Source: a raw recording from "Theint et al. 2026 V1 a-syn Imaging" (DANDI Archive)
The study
Lewy body dementias involve alpha-synuclein aggregates in cortical neurons and impaired visual perception. Thy1-jRGECO1a mice received alpha-synuclein pre-formed fibrils, which seed aggregates, or a control solution in primary visual cortex (V1), and were imaged awake through a cranial window over the following months.

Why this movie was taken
It is one of many recordings, of gratings or a black screen, made at several times after injection; nobody picked it for what it shows. Mouse 904, awake and head-fixed, upper layers of V1, 2 months after injection; fibril or control is not stated. Left: jRGECO1a fluorescence, brighter when neurons and their processes fire; it does not report aggregates. Right: same field, dF/F against each pixel's 30th percentile in this clip, 0% (black) to +96% (white), smoothed; faint flickering grain is photon noise. By protocol, gratings in one of 8 directions were shown to the opposite eye for 1 s, with 3 s gray between; onsets and directions are not in the file. Excerpt of 59.6 s, 150 frames, each averaging 4 raw frames (10 Hz; 0.4 s per frame), so fast events are blurred. Frames were rigidly aligned; motion in depth remains and bleaching is uncorrected. Pixels 1.1 µm; may be rotated or mirrored.

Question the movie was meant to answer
Which cells or processes, if any, change in brightness while gratings are shown, when, and how strongly?

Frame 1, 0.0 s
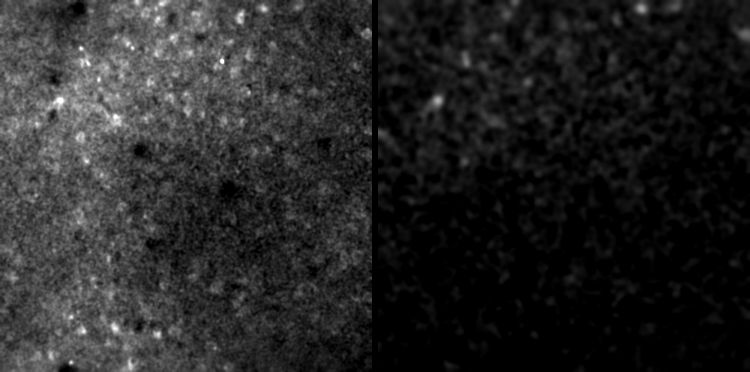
These are the upper layers of mouse primary visual cortex, where excitatory neurons, mainly pyramidal cells, lie in a felt of dendrites and axons (neuropil). When a neuron fires, calcium enters through voltage-gated channels, binds jRGECO1a and brightens it. In V1 of anaesthetised Thy1-jRGECO1a mice the signal then halves in only about 0.11 to 0.18 s (PMC6181368), so a cell that stops firing can be nearly dark one frame later. Many mouse V1 cells prefer particular grating directions, so each stimulus should recruit a different subset, while locomotion and arousal can also drive activity. The recording asks who responds two months after injection, without showing whether aggregates are present.

Faintly labelled somata about 10 µm across sit in diffuse neuropil fluorescence, and the unlabelled round gaps are probably blood vessels cut across. The network is mostly quiet: nearly all tissue lies close to its own baseline. One compact structure stands clearly above it, at about +50%, with a short tail that suggests a soma and its proximal dendrite, and a few weaker spots accompany it, including some at the field's edge. These are probably cells or processes with raised calcium from recent firing. Neuropil in that half of the field is also slightly raised, which could be weak shared activity, but early bleaching or a depth shift could mimic it. With no stimulus times, none of this can yet be called visual.

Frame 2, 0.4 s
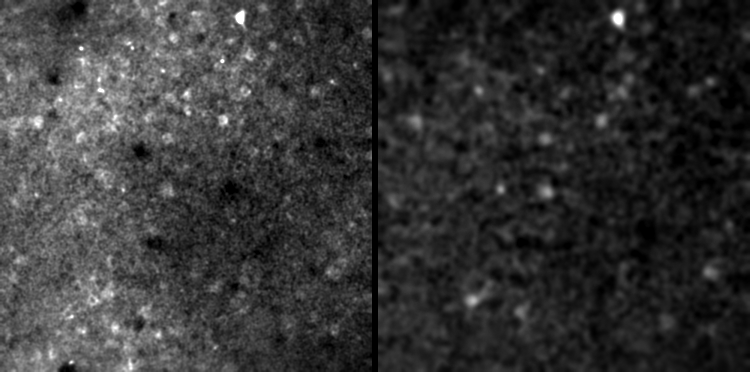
A scattered set of neurons has become active within 0.4 s. One compact soma is now the strongest signal, about 70% above its baseline, which fits a burst of spikes loading it with calcium. Elsewhere, several separate soma-sized spots rise more weakly, one with a short process that could be a proximal dendrite, while most neighbours stay near baseline. Such sparse recruitment would suit direction-tuned cells answering a grating, but spontaneous or arousal-driven firing would look the same.

Neuropil has brightened across the field, from about +3% to +14%, most clearly in the half that was darkest, so the tissue-wide change cannot be bleaching, which only dims. Fine landmarks are as sharp as before, so a depth shift is unlikely to have produced it; shared synaptic input to the network fits better. The tailed structure seen first has already fallen from about +50% to +20%, as expected with this fast indicator if the cell stopped firing.

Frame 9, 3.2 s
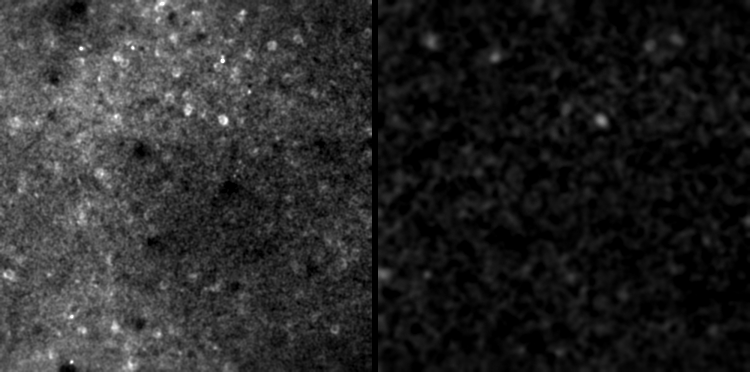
Network activity came in two waves and has now died down, leaving the field mostly quiet. The strongest soma stayed bright through 0.8 s, dimmed by 1.2 s and was near its earlier level by 1.6 s, as expected when spiking stops and calcium is pumped out. Neuropil fell with it to about +7%, but rose again field-wide at 2.0 s, to about +16%, the highest so far, before declining to +5%. An edge soma was strong in that second wave, with weaker cells at the opposite side.

The cells did not switch off together. Near the opposite edge from the first soma, a few somata peaked around 0.8 s, one remaining active until 1.6 s, while another scattered set rose at 1.2 to 1.6 s. One soma, active at 0.4 s, brightened again at 1.6 s, partly faded by 2.4 s, and is up again now, probably from repeated firing. Landmarks stayed mostly sharp, so separate spike timing explains this turnover better than a changing depth.

Two waves about 1.2 to 1.6 s apart could follow the onset and end of a 1 s grating, but without onsets, spontaneous or arousal-related activity fits equally well.

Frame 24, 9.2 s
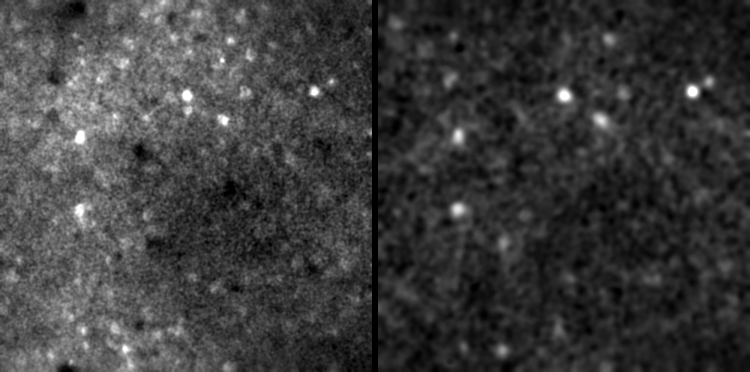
A wider group of neurons has joined in a new burst, the strongest so far. By 9.2 s five separated somata are clearly active, two near the top of the dF/F scale, while most neighbours stay low. Neuropil is also raised, to about +17%, which suits shared synaptic drive to the network, with only some cells driven to fire strongly.

Before this, activity was sparse and moved between cells. One soma was strongly active at 4.0 s, low at 5.2 s, bright again at 6.0 s, fainter at 6.4 s and bright a third time at 7.2 s, so it fired repeatedly. Its close neighbour, already up at 8.0 s, is now among the brightest, whereas the first cell has faded, showing that adjacent cells fire independently. The soma modestly active at 3.2 s has returned.

From about 6.4 s fine puncta lost roughly a quarter to a half of their contrast and have not yet recovered, so the tissue did move in depth here; the size of this burst, and which cells seem to join it, are therefore less certain. The burst begins about two 4 s stimulus cycles after the first, but the 6.0 and 7.2 s firing fits that rhythm poorly; a visual cause remains unproven.

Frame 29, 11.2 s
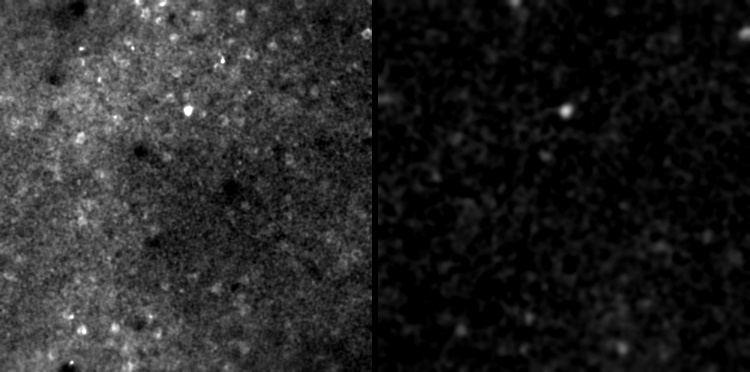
The burst has ended, and one neuron has fired after it. The participating cells shut off in sequence: one soma faded by 9.6 s and most others fell sharply by 10.0 s, when a single cell was still strong; nearly all were close to the surrounding tissue by 10.4 s. Staggered spiking ends followed by calcium clearance would explain this. Fine puncta sharpened from 9.6 s as the tissue returned in depth, which may add to it, though at least one faded soma is still dimly visible, which favours a real calcium fall there.

Neuropil remained diffusely raised at 10.4 to 10.8 s, at about +16% with hardly any strong somata, then dropped to +3% within 0.4 s. By then the focus was steady, and this indicator halves in under 0.2 s, so the drop fits shared input or arousal subsiding.

The soma rising from 10.8 s lies beside one of the burst's brightest cells, which stays quiet, and is the neuron active at 4.0, 6.0 and 7.2 s. Its intervals of 2.0, 1.2 and 4.0 s show no regular rhythm. A cell at the field's edge, also bright at 7.2 s, rises alongside it, 4 s later; two events are too few to call that visual.

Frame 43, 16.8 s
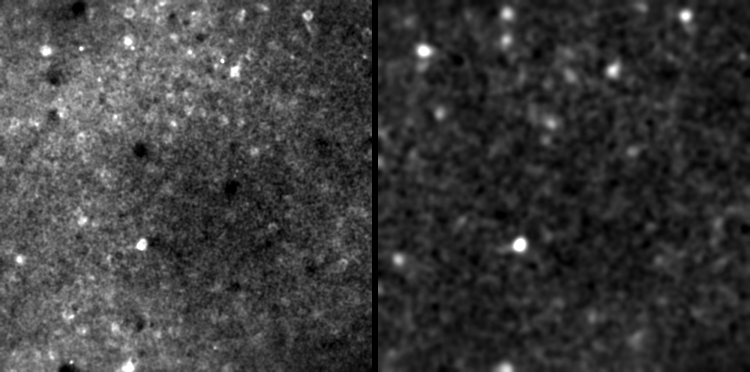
A second broad burst has recruited neurons across the field, after about five seconds in which activity was sparse and passed between cells. By 16.8 s at least six somata are strongly active, some well above the top of the dF/F scale, and neuropil is raised almost everywhere, to about +17%. Shared drive, from a grating or from arousal, could depolarise the whole network while only some cells fire strongly.

Beforehand the whole field dipped at 11.6 s and the 11.2 s neuron was already near baseline. Another soma was strong at 12.8 to 13.2 s and largely gone at 14.0 s, as a different one peaked. The burst then built up over 0.8 s: its brightest cell was weakly up at 16.0 s and near the top of the scale at 16.4 s, when a second soma was also strong. This graded rise, with fine puncta keeping their contrast, points to real firing rather than a depth shift.

The repeating neuron of the earlier intervals returned only faintly at 14.8 to 16.0 s and is missing from this burst. The broad bursts lie about 8 s apart, near two stimulus cycles, which is suggestive, but three events cannot establish a visual cause.

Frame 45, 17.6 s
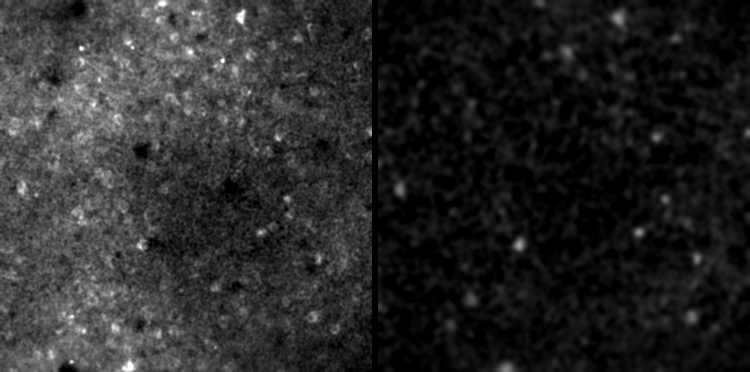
The second burst has collapsed, and the network is quieter than at any point in the last second. Most of its somata fell to faint or baseline levels by 17.2 s, while the brightest cell at 16.8 s stayed strong and is fading step by step, which suits firing that lasted longer there, followed by calcium clearance. Neuropil dropped in two steps, from +17% to +9% and +5%, consistent with shared drive or arousal withdrawing.

A different scattered set of somata is now modestly up, at roughly +45 to +60%, several in the half that took little part in the burst, and one with a triangular, pyramidal-like outline. At least three of these cells were already rising at 17.2 s, so they are probably firing late, about 0.8 s after the burst's peak. Falls from strong to almost nothing within 0.4 s are expected with this indicator once spiking stops, and fine puncta kept their contrast throughout, so movement in depth is not needed to explain the exchange. Sequential recruitment of this kind could follow one stimulus, but it cannot yet be tied to a grating.

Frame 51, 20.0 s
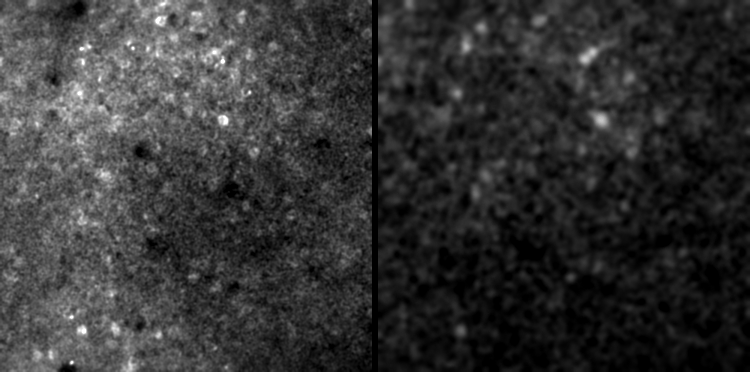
The network has passed through a near-silent spell and is now being recruited again, mainly in one half of the field. At 20.0 s one soma and an elongated structure, possibly a soma with its proximal dendrite, are clearly active, both about 70% above baseline. Several others are weaker, and neuropil is raised around them, which suits input shared by local cells.

The 17.6 s set dimmed by 18.0 s and was essentially gone by 18.4 s, with the triangular cell still visible as its dF/F fell, as real calcium clearance would leave it. One edge soma then fired, strong at 18.8 to 19.2 s and quiet by 19.6 s, beginning over a brief field-wide neuropil rise. It is the cell that was active at 7.2 and 11.2 s, so its firing has recurred at intervals of 4 and 8 s.

At 19.6 s nearly the whole tissue lay at or just below its usual low level, then rebounded by about 14% within 0.4 s. Landmarks stayed sharp through both steps, so withdrawal and return of shared input is more likely than movement. The new recruitment begins a little under 4 s after the last burst built up, a loose match to the stimulus cycle.

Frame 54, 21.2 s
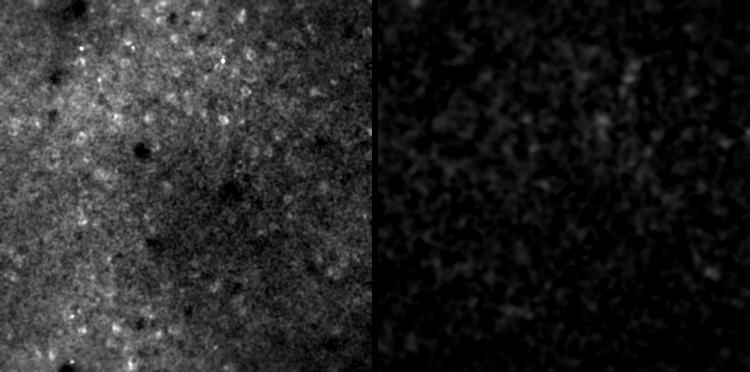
The local recruitment became a brief burst in a small group of neighbouring neurons, and the network is now nearly silent. The soma active at 20.0 s reached the top of the dF/F scale at 20.4 s, as two touching neurons nearby rose with it and a few scattered cells rose more weakly. By 20.8 s the first soma was dimming, while one of the touching pair stayed very bright and its partner faded, so even adjacent cells differ in how long they fire. All three have since fallen to faint remnants. Their outlines are still dimly visible in the raw fluorescence, which favours real calcium clearance over loss from focus.

The elongated structure faded in steps, from about +75% at 20.0 s to +31% and +21% in the next two frames, while puncta stayed sharp, so it too probably fired briefly. Neuropil dropped field-wide from +11% to +3% between 20.8 and 21.2 s, at a speed this indicator's fast decay allows as shared input ends.

The 20.4 s peak follows the 16.8 s burst by 3.6 s, close to one stimulus cycle, but involves far fewer cells, so a grating response is plausible rather than shown.

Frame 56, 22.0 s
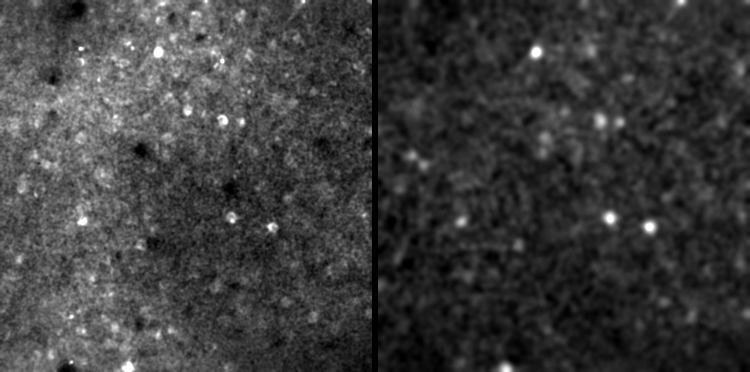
The network has left its near-silent state, and a small, dispersed set of neurons is firing in succession. The soma that led the 20.4 s burst, only faintly raised at 21.2 s, became strong again by 21.6 s and has since dimmed slightly, while its close neighbour has risen a little. A second cell, also active from 21.6 s, is now brighter and has been joined by a nearby soma and a more distant one, all three at or near the top of the dF/F scale. Two weaker cells up at 21.6 s have already faded. This turnover suits different spike timing in each cell.

Neuropil has risen in two steps across the field, to about +18%, probably from shared input or arousal. A thin process has appeared at the field's edge, but fine puncta keep their contrast and landmarks hold, so firing rather than a depth shift explains the rise.

Recruitment only about 1.6 s after the 20.4 s peak means that both episodes cannot be onset responses to gratings 4 s apart. It could, however, be a second phase of the same response, for example to the grating's end: the first seconds of the clip also held two neuropil waves about that far apart. Spontaneous or state-related activity remains possible.

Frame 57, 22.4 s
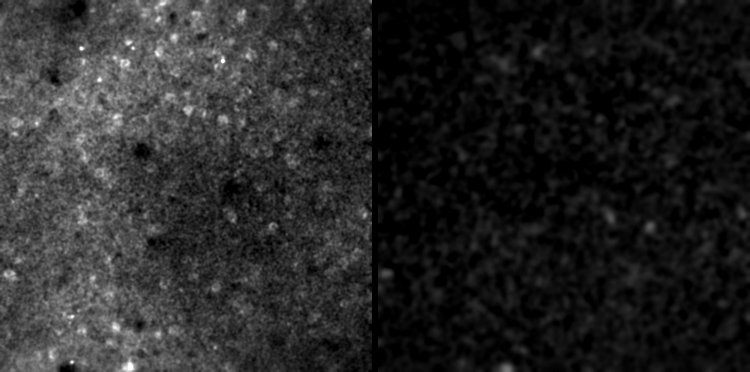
The brief recruitment has ended almost everywhere at once, leaving the network nearly silent again. The three somata brightest at 22.0 s have all fallen within 0.4 s to about 30 to 40% above baseline, roughly a quarter to two fifths of their peaks; the weaker cells are close to baseline, and a soma at the field's edge stays modestly raised. Neuropil has also dropped across the field, from about +18% to +5%.

Calcium clearance after spiking stops can account for this. In Thy1-jRGECO1a mice the signal halves in 0.11 to 0.18 s (PMC6181368), so a remnant of this size after one frame is what simultaneous silence should leave, and the three somata are still dimly outlined in the raw fluorescence. Fine puncta barely changed, so the tissue did not obviously move.

Many cells stopping together, along with the neuropil, suggests that a shared input ended. Whether that input was a grating, its offset or a change of state cannot be read from this interval.

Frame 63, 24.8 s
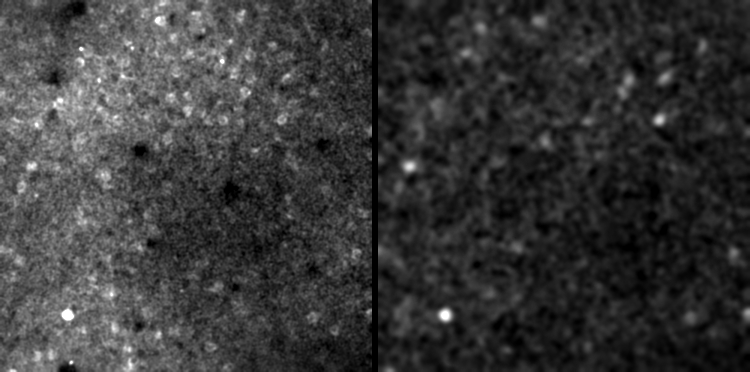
The network is firing again after its near-silence, first one cell at a time and now as a small, dispersed group. One soma rose faintly at 22.8 s, was strong almost alone at 23.2 s and had gone by 23.6 s, when two distant somata became bright; both were fading by 24.0 s. Two further neurons then built up from 24.4 s: one is now near the top of the dF/F scale, the other strong, with several weaker somata alongside. Such turnover suits separate spike bursts in different cells.

Neuropil rose at 23.6 s, dropped to or below baseline across most of the tissue at 24.0 s and has climbed again to about +15%. Fine puncta and other landmarks stayed in focus throughout, so shared input or arousal is the likelier cause. The brightest soma's change from a ring to a filled disc may simply be display saturation.

This recruitment comes 8 s after the 16.8 s burst and about 4 s after the 20.4 s peak. With 0.4, 9.2, 16.8, 20.4 and 24.8 s now falling in the same part of a 4 s cycle, stimulus locking of the population is becoming plausible, though the cells involved change each time.

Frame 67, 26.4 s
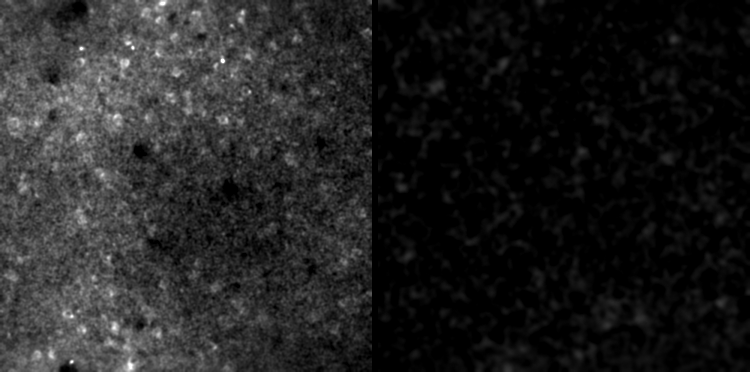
The recruitment broke up cell by cell and ended in near-silence. One of the two strongest somata at 24.8 s stayed bright through 25.2 s, while the other had fallen most of the way to baseline and a third neuron jumped to near the top of the dF/F scale, probably from a brief spike burst. By 25.6 s both bright cells had dimmed to faint patches and a few close neighbours were weakly up. The first declined in steps, about +75, +61, +43, +22 and +7%, as dwindling spikes and calcium clearance would produce, and the third neuron lost about half its signal per frame.

Near the field's edge, a soma beside the faded 24.8 s cell stayed weakly raised, then became strong at 26.0 s, again showing separate timing in neighbours.

At 26.4 s nearly everything, neuropil included, lies close to or below baseline. Neuropil had been falling for over a second and the puncta remain sharp, so this is more likely a true lull than defocus. Somata peaking at 24.8, 25.2 and 26.0 s do not form one synchronous response; tuned cells answering one stimulus at different delays could do this, but so could ongoing activity.

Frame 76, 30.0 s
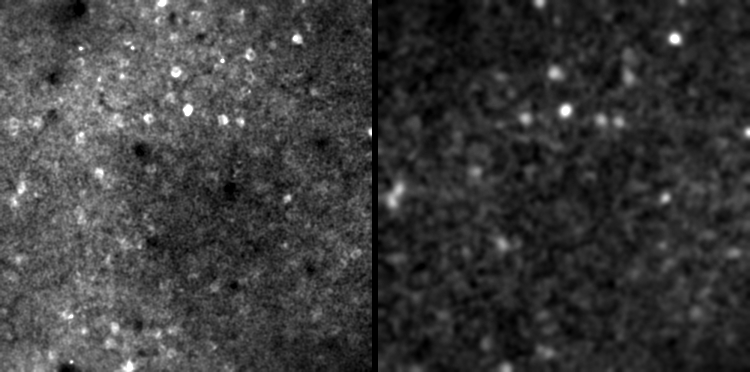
The network has moved from near-silence through firing in single cells to a broader recruitment of neurons, most of them in one half of the field. One soma flared almost alone at 26.8 to 27.2 s and was near baseline by 27.6 s; the same cell had flared at 6.8 s, 20 s earlier. Only weak, scattered spots followed, until somata at two opposite edges rose at 28.4 s and three widely separated cells stood out at 28.8 s. Two of these had gone by 29.6 s, while the third is still bright at 30.0 s, so it fired for over 1.5 s.

Another neuron, faintly raised at 28.4 to 28.8 s, was among the brightest by 29.6 s and is now slightly lower. Several more somata have joined it, with neuropil raised field-wide to about +17%, as shared input or arousal would produce. Fine puncta keep their contrast, and at least two of the joining cells were already weakly up at 29.6 s, which supports real firing.

The 28.8 s activity falls 4 s after that at 24.8 s. The wider recruitment comes 1.2 s later in mostly different cells, but exactly 8 s after the similar second wave at 22.0 s, so both waves fit a 4 s cycle.

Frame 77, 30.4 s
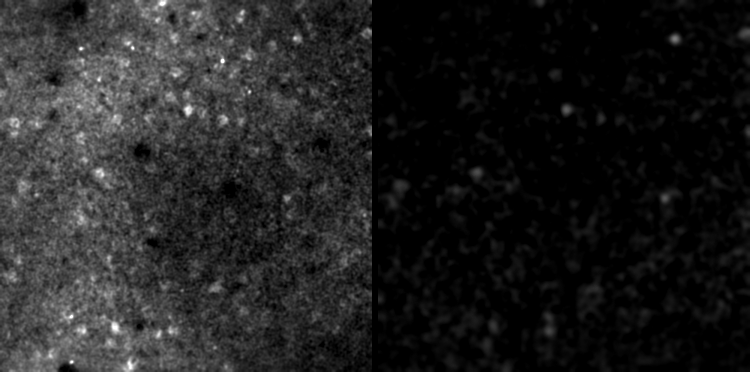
The recruitment has ended across almost the whole field within 0.4 s. The two strongest somata of 30.0 s have fallen to modest or faint remnants, their weaker companions are faint or gone, and neuropil has dropped from about +17% to baseline, lowest in the half where most of the activity had been. Residual signal in cells that had been active suits calcium being pumped out after spiking stops, and several of these somata are still visible in raw fluorescence.

The fall is steep but within what this fast indicator allows once input stops, and fine puncta hardly changed, so there is no sign that the tissue moved. One soma in the other half held roughly steady against the general drop, and another at the field's edge is newly but weakly raised, so a few cells are firing out of step with the rest.

Field-wide neuropil peaks at 2.0, 22.0 and 30.0 s, the last two each followed by a collapse in the next frame, sit at the same point of a 4 s cycle. A stimulus event at that moment, perhaps a grating's end, would explain such simultaneity, though without logged onsets it remains an inference.

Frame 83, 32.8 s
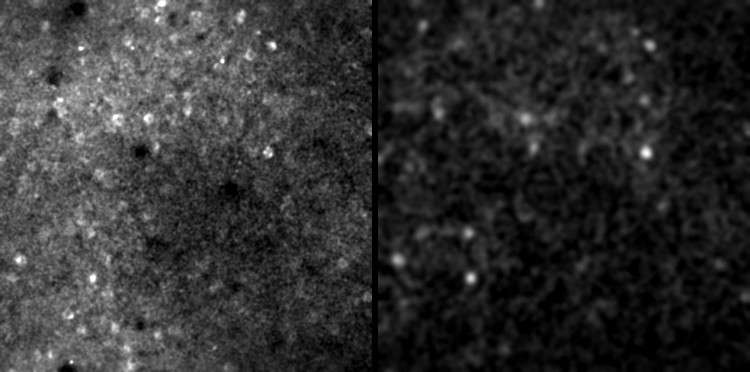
The network stayed active through a relay of single neurons and is now being recruited more broadly again. The edge soma that was weakly raised at 30.4 s reached the top of the dF/F scale at 30.8 to 31.2 s and was faint by 31.6 s. It is the cell that fired around 7.2, 11.2 and 19.2 s, so its firing has now recurred at intervals of 4, 8 and 12 s. That is the best single-cell sign so far of locking to the stimulus cycle, and it comes while neuropil is low. A second soma followed almost the same course. Fine puncta stayed sharp, making movement an unlikely cause of these two rises.

At 32.0 s one cell was strong as its neighbour built up, outlasting it at 32.4 s. Now several others are active, including one that had risen only faintly at 32.4 s, beside a cell now dimming.

Neuropil fell to or below baseline at 31.6 s, then rose over 1.2 s to about +10%, with landmarks in focus, which suits growing shared input. This recruitment comes 4 s after that at 28.8 s and 8 s after that at 24.8 s. The cells change, as direction tuning would require, but the timing now favours a grating-driven population response.

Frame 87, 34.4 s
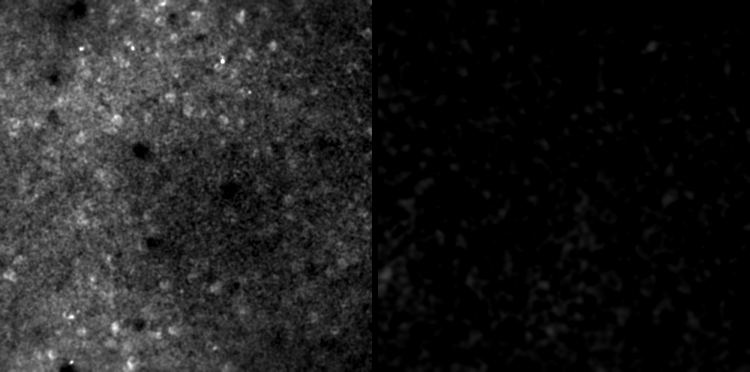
The recruitment has ended in near-silence, after its participating cells peaked and faded at different times. A soma near the field's edge, already active at 32.8 s, reached the top of the dF/F scale at 33.2 s and was modest at 33.6 to 34.0 s before fading. This stepped decline suits a spike burst followed by calcium clearance. A nearby soma had begun fading earlier, while in the other half one of the brightest cells dimmed as two neighbouring somata stayed up or rose.

By 33.6 s most of the group was near baseline and neuropil had dropped to about +4%. One previously quiet soma then became strong at 34.0 s, as neuropil rose again across the field to about +9%, forming a second, smaller wave 1.2 s after the first, as at 28.8 and 30.0 s, and exactly 4 s after the latter.

Now nearly everything lies at or below baseline. Losing that soma and the neuropil signal together within 0.4 s is within this indicator's decay once firing stops, and fine puncta remain sharp. The repeated pair of waves at 4 s spacing points to stimulus-linked drive, although nothing here says which wave is the grating's onset.

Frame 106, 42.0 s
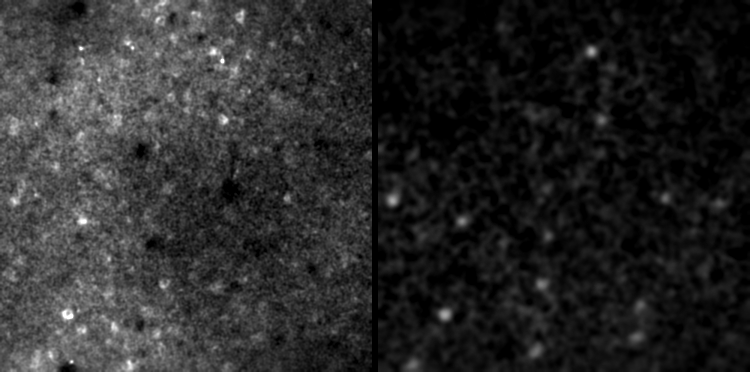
The network again passed from near-silence through sparse firing to broad recruitment. At 35.6 s two neighbouring somata were active; at 36.4 s about eight scattered cells were up, one of them strongly, and by 36.8 s most had faded while one of the first pair stayed raised. Almost all were quiet by 38.4 s. At 38.8 to 39.2 s one soma was very bright, 12 s after it flared at 26.8 to 27.2 s, and it was fading by 39.6 s. Neuropil then lay about 10% below its usual low level, the deepest lull so far; the focus held, so waning input is likelier than movement, with slow bleaching perhaps adding a little.

By 40.8 s neuropil was raised field-wide, with several somata active, and now a largely different set is bright. This suits shared drive reaching changing cells, but a dark line beside one vessel gap may mark a shift in depth just beginning.

One isolated soma active at 36.8 s returned at 40.4 to 40.8 s, about 4 s later and quiet in between. Recruitments at 36.4, 40.8 and 41.6 to 42.0 s again occupy the same part of the 4 s cycle as earlier ones. Individual cells vary from cycle to cycle, but the population rhythm now makes a visual drive likely.

